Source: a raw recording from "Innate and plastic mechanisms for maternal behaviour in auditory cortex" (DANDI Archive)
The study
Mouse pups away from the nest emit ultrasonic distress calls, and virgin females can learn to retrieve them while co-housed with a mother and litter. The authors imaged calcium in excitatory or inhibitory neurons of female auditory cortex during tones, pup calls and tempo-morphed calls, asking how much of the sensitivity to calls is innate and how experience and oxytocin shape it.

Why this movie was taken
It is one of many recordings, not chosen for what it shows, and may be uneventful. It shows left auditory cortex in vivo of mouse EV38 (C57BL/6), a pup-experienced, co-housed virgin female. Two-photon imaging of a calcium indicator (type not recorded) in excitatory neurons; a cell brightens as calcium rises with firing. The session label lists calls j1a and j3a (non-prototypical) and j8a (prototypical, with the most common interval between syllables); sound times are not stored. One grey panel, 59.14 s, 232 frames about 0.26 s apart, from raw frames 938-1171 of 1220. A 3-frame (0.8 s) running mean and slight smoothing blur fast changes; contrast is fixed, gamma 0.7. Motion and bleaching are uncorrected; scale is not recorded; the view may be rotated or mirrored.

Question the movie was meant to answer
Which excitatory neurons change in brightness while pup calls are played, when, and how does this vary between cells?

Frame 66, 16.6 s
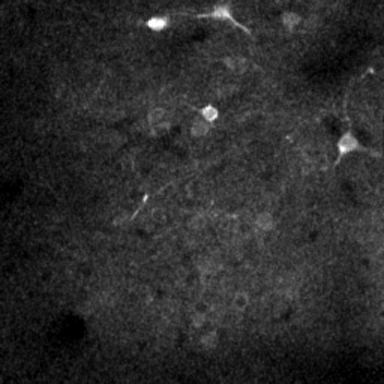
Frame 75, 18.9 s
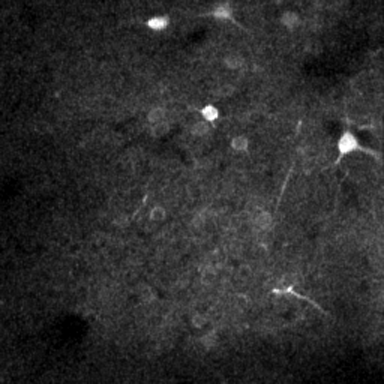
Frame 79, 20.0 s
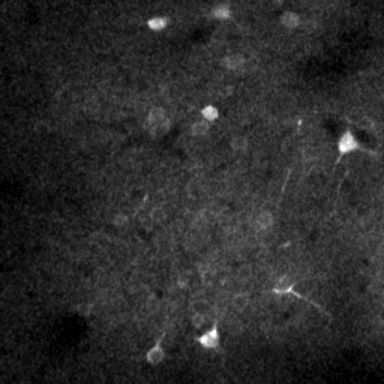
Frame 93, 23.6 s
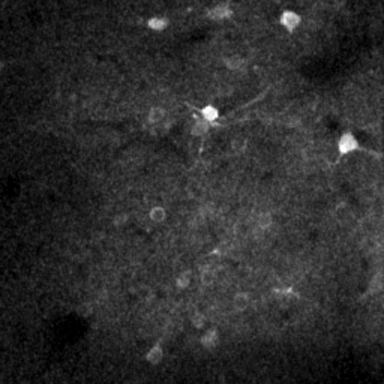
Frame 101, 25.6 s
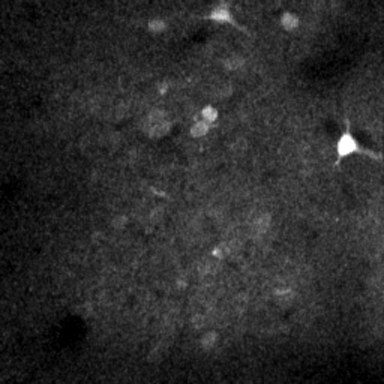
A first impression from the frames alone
Nearly the same five-part ensemble lights twice, about 30 s apart. At 16.6-16.9 s four neurons and one oblique neurite segment are lit together: the compact upper-edge soma, the star-shaped cell, the upper paired cell and the vessel-side neuron. The same members, including the oblique segment and the curved process above the vessel-side cell, are lit again at 46.1-47.1 s. Burst 3 at 23.6-25.3 s uses some of these cells but not the oblique segment. The second occurrence differs: the star-shaped cell leads by about 1.5 s, the paired cell is weaker, and a process-bearing soma and a small lower cell join. My notes stress that each burst recruits a different mix and miss this recurrence. A repeated identical call could produce it, as could spontaneous reactivation of a cortical ensemble; without sound times these cannot be separated. Two occurrences could also arise by chance among frequently active cells.

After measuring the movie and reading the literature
Same five structures brighten together in two bursts
In one minute of recording from a mouse's hearing cortex, the same four nerve cells and one nerve fibre brightened together in 2 of 11 bursts, 30 seconds apart, but whether this reflects a repeated sound, an inner pattern or busy cells meeting by chance cannot be told.

Two tests that this claim needs cannot be run: aligning the bursts to the sounds, and searching all 1220 raw frames. A third, correcting for having picked the best-matching pair, came out against a special pair.

The two bursts themselves are real. A compact soma, a star-shaped cell, the upper of two touching cells, a cell beside a vessel and a short oblique fibre all brighten in 2 of 11 bursts, at frames 66 and 182, about 30 s apart. This holds at every cut from 0.5 to 1.25 in relative brightness; at the loosest cut it becomes 4 of 11. The fibre is the same object both times, with the same knot and faint extension. The image moves by at most 0.6 px. The excerpt is a running mean of three frames, which blurs fast order; blurring it again leaves the same two bursts at most cuts. Averaging therefore did not create the match, but a 59 s excerpt limits what can be claimed, and saturation caps the brightest cells.

The repeat is not exact. The star cell leads the second burst by 5-6 frames, and three further structures join. The fibre also lights at 76 with two of the cells, and the members join other bursts separately.

Is the overlap more than busy cells would give? Evidence for: a permutation of these five parts gives p 0.001-0.025, but the parts were chosen because they matched. With each cell's activity and each burst's size kept, the pair stands out nominally in five of six settings, and overlaps in the movie as a whole narrowly exceed that null (p about 0.04). Evidence against: corrected for 66 pairs, p is 0.13-1.0; the bursts at 94 and 120 are more alike in five of six settings; hand-drawn structures give p=0.055; and whole-image similarity of 66 to 183 (0.60) equals that to 153 (0.59).

No clean repeat was found in 5 other movies; two apparent ones coincide with image motion. The same parts could not be followed in another field.

Seen: recurrence of five parts in 2 of 11 bursts. Untested: why. Overlapping bursts among active cells is the best reading, at about 50%; a repeated call and spontaneous reactivation remain open. The paper could not be opened. Recurring co-active groups are established in visual cortex (PMC8376248), and variable ensembles to repeated sounds in auditory cortex (PMC12685297). The observation holds, and it is ordinary.

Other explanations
1. The same call repeated recruits the same cells, about 25%. For: three calls were listed; onsets are close within the first burst. Against: no sound times; the star cell leads by 5-6 frames at the second; burst times are not significantly periodic (p=0.21); a guessed 40-frame trial is not supported here (p=0.15). Unit-level periodicity near 29.5 frames did exceed a null, but one that breaks synchrony.
2. Spontaneous reactivation of a defined ensemble, about 20%. For: nominal overlap excess. Against: 59 s only, no silent period, another burst pair as alike.
3. Motion, focus, averaging or display artefact, about 2%. Against: shifts at most 0.6 px, sharp same-place structures beside cells that stay dark. An extra 3-frame blur leaves the same two bursts at cuts of 0.5-1.0 (at 1.25 only burst 66 remains).
4. The fibre belongs to one of the lit somata, so five parts are fewer than five neurons, about 3% as the whole account. Onset correlations of fibre with somata are only 0.11-0.47, and it is near-dark in bursts when they light; not excluded.

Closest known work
Nearest opened: PMC8376248 (passages read): in awake mouse visual cortex, groups of neurons are co-active repeatedly in spontaneous and evoked activity, beyond shuffles. Same: recurring co-active groups. Differs: visual cortex, long recordings, known stimuli. What is left as new here is only the example: auditory cortex of a pup-experienced virgin, with a fibre among the parts.
PMC12685297 (passages read): in mouse auditory cortex, repeats of one sound activate differing small ensembles. Same: area, method, variable membership. Differs: tones with known times, optogenetics.
PMC4697675 (opening seen in a check, not opened): local auditory cortex activity falls into few states; a model abstract citing earlier imaging.
PMC8387235 (passages read): auditory cortex responses to pup calls rise during co-housing by single units and photometry; no two-photon ensemble recurrence in the passages read.

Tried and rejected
Independent circular shifts per unit: they break all synchrony, so any bursty movie looks significant (0.81 against null 95% 0.55). The search-wide version gives a largest shared set of 8 (about 4% of shuffles reach it), but at frames 90 and 118, not this pair. Uncollapsed overlap of 10 units, p<0.001: four of the ten points lie on the vessel-side cell and its processes. Loose-event joint count of all five, five windows at 9 frames and one at 5 frames (p 0.03 or less): admits weak fibre bumps and uses the same shift null. Burst periodicity: p=0.21 at event level. 40-frame trial locking: p=0.15 here; small p in 564, 618, 617 and 956 rests on the synchrony-breaking null. Apparent repeats in 560 and 956: confounded by motion.

